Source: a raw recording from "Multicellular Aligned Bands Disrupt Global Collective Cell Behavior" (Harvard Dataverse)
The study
The authors confine primary pig aortic valve interstitial cells to small circular collagen islands microcontact-printed on soft polyacrylamide gels (about 20 kPa), and examine how the cells behave collectively over days in culture. The cell type is inferred from the paper; the files are unlabelled.

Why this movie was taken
It is one of many untreated islands photographed about once a day, a series separate from the archive's time-lapse and calcium-depletion experiments. It was not chosen for what it shows and may be uneventful. The island is nominally 400 µm across, in standard medium (DMEM, 10% serum). Grey is 10x phase contrast, about 1 µm per pixel (inferred). There are three frames: culture day 1 (0.0 h, about 24 h after seeding), day 2 (27.4 h) and day 3 (50.8 h). Per the paper, medium was changed every 48 h and a caspase dye, not shown here, was added before imaging. The island was relocated and cropped at each visit, so position, focus and contrast vary, and single cells cannot be followed between frames. Each frame was evened for illumination and given one fixed contrast.

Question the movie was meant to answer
How are the cells arranged on the island at each daily visit, and does their arrangement, shape or coverage of the island differ between visits?

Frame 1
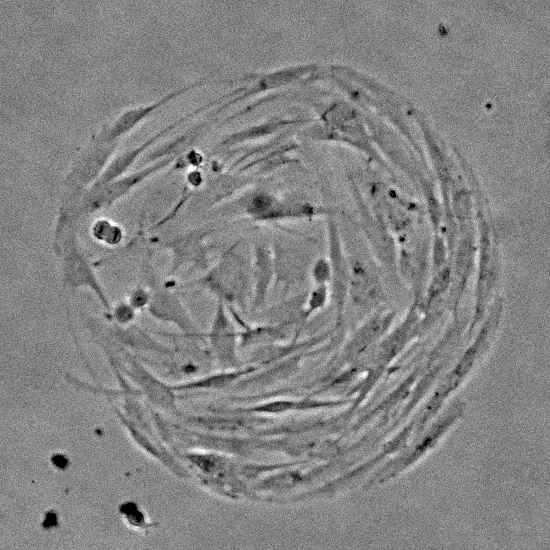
Valve interstitial cells are the fibroblast-like cells that maintain the collagen-rich matrix of the aortic valve leaflet. Here they grip printed collagen, normally through integrins, and pull on the soft gel with actomyosin, while cell-cell contacts can pass tension between neighbours. The surrounding polyacrylamide offers almost no adhesion, so the island's edge acts as a boundary for the whole community. The daily visits ask whether the arrangement set by that boundary persists, tightens or breaks down as the cells crowd, pull, divide or die.

One day after seeding, the cells have already spread over most of the island and organised into a circumferential band. Long spindle cells lie side by side along the margin, several cells deep, especially on the lower and right sides. Contact guidance at the edge, passed inward by neighbour alignment, probably produces this order. Toward the centre and left the cells are sparser, broader and more variably oriented, and very thin lamellae are hard to tell from bare collagen. A rounded, bright-rimmed doublet near the left margin, with a dark bar in each half, is probably a cell finishing mitosis. Other paired round bodies could be recent daughters or poorly attached or dying cells; phase contrast alone cannot decide.

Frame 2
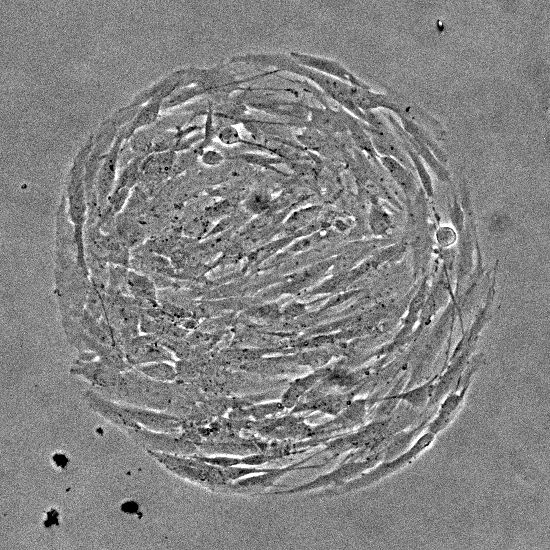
Over this day the valve cells have turned a ring with a loose centre into a nearly continuous sheet whose core shares one direction. On day 1 the central cells had almost no common orientation; now most lie within a narrow spread around one axis, about 20 degrees off the transverse. The change is uneven. From the middle toward the right, cells are narrow and parallel, while many in the once sparse left interior still look broad and polygonal. Division in serum, suggested by the earlier doublet, probably added cells, while spreading and migration filled gaps; sharper focus may exaggerate the increase.

The margin is as circumferential as before, so edge guidance persists, but the interior does not simply continue the circles: on the right, central cells meet the band at a steep angle. In other confined spindle-cell layers, crowded neighbours align with each other, and a circular edge forces mismatches in orientation; that probably applies here.

The sheet still reaches nearly the whole printed edge, so adhesion is holding against whatever tension the cells generate. A bright-rimmed round cell near the right margin may be entering mitosis or detaching. The more numerous dark granules could be vesicles or debris, and do not establish death.

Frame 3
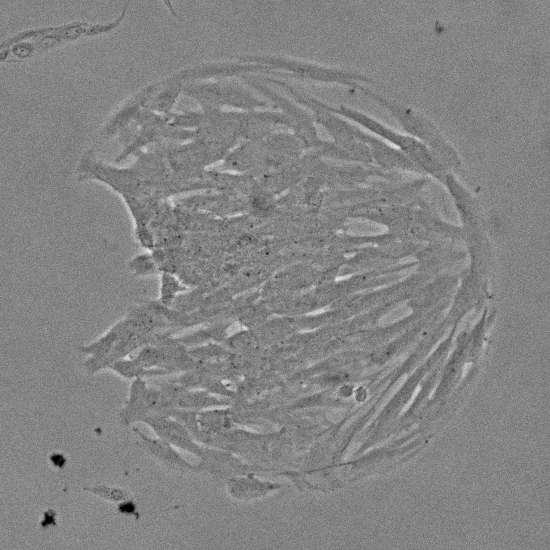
The cell sheet has come away from part of its left margin. The bare bay reaches inward about 100 µm, a quarter of the island's width, and costs roughly a tenth of the covered area, while the opposite margin stays in place. The new edge bows inward between projecting cells whose tips still sit on the original circle, the shape expected when a contractile sheet hangs from a few remaining adhesions. Probably actomyosin tension carried through cell-cell contacts exceeded local grip; some confined fibroblasts retract this way on soft gels (PMC8478414). Collagen peeling, local cell loss or disturbance at a medium change could also start it, and a daily visit cannot show whether it tore suddenly or crept.

The retraction did not create the cross-island order. The core keeps nearly the axis it had on day 2, and that axis now extends farther outward, replacing circular alignment at mid-radius and fanning into the right-hand band. Elongated gaps lie between the parallel cells; tension along the axis could open them, but so could cells narrowing or leaving. Paired round bodies could be dividing or dying.

Spread cells now also lie outside the island, so the surrounding gel is not completely non-adhesive to them; their origin is unknown.

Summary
Valve interstitial cells grip printed collagen and pull on it and, through cell contacts, probably on each other. The nearly non-adhesive surroundings make the island's edge both a guide for alignment and the line where adhesion must resist that pull. At 0 h (culture day 1), long cells already formed a circumferential band around a sparser, more variably oriented centre. By 27.4 h (labelled 25 h), cells crowded the interior and most of the core shared one slanting axis, although cells toward the left stayed broader; the band persisted and the margin stayed essentially complete. Division and spreading probably both contributed. By 50.8 h, part of the left margin had retracted by about a quarter of the island's width (roughly 100 µm) at its deepest, leaving a scalloped edge between projecting cells still at the original boundary. The shared axis, already present on day 2, had spread outward at the expense of circular alignment. Tension exceeding local adhesion is the likeliest explanation, but force was not measured, and collagen failure, prior cell loss or disturbance during handling remains possible. Spread cells also appeared outside the island.

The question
The movie answers this clearly for arrangement and coverage on this one island, and partly for cell shape. On day 1 (0 h), the cells form a circumferential band around a loosely ordered centre. On day 2 (27.4 h), the band remains around a nearly continuous interior with a shared axis. On day 3 (50.8 h), a bay in the left margin has bared about a tenth of the covered area and the remaining interior cells run mainly across the island. Many cells from the middle rightward look narrower from day 2, although crowding and focus limit that reading. Three daily views cannot show how or when the sheet retracted, or whether cells died. Other untreated islands show that outcomes vary: one of three examined opened large bays by day 3 and collapsed to a clump and scattered cells by day 4, while the other two kept most of their coverage.

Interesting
First, the margin failed near one end of the interior axis seen on day 2, on a side that was sparsely filled on day 1. On the sibling island that collapsed, bays opened by day 3 near both ends of its day 2 axis. Aligned cells may pull end-on against a weakly held margin; detached fibroblast sheets do contract most along their alignment direction (PMC13274700). Confidence is low to moderate from two islands, and aligned siblings that kept most of their coverage show alignment alone is not enough. Orientation maps with traction microscopy across many islands could test whether alignment or early density predicts the failure site.

Second, the day 3 free edge arcs between projecting cells, while smooth, curved strands bridge openings near the opposite margin. Both could be tension-bearing multicellular arcs. Confidence is moderate for the geometry and low for the mechanism; staining actin, phosphomyosin, cadherins and paxillin, then cutting the arcs by laser, would test it.

Third, an elongated, apparently multicellular strand and a lone spindle cell lie beyond the island on day 3. Cells may escape, arrive from elsewhere, or adhere to newly deposited matrix. Off-island cells also occur beside sibling islands whose sheets had not visibly retracted, so retraction is not required. Their presence is clear but their origin is unknown; labelled-cell time-lapse and staining for collagen and fibronectin would separate these possibilities.

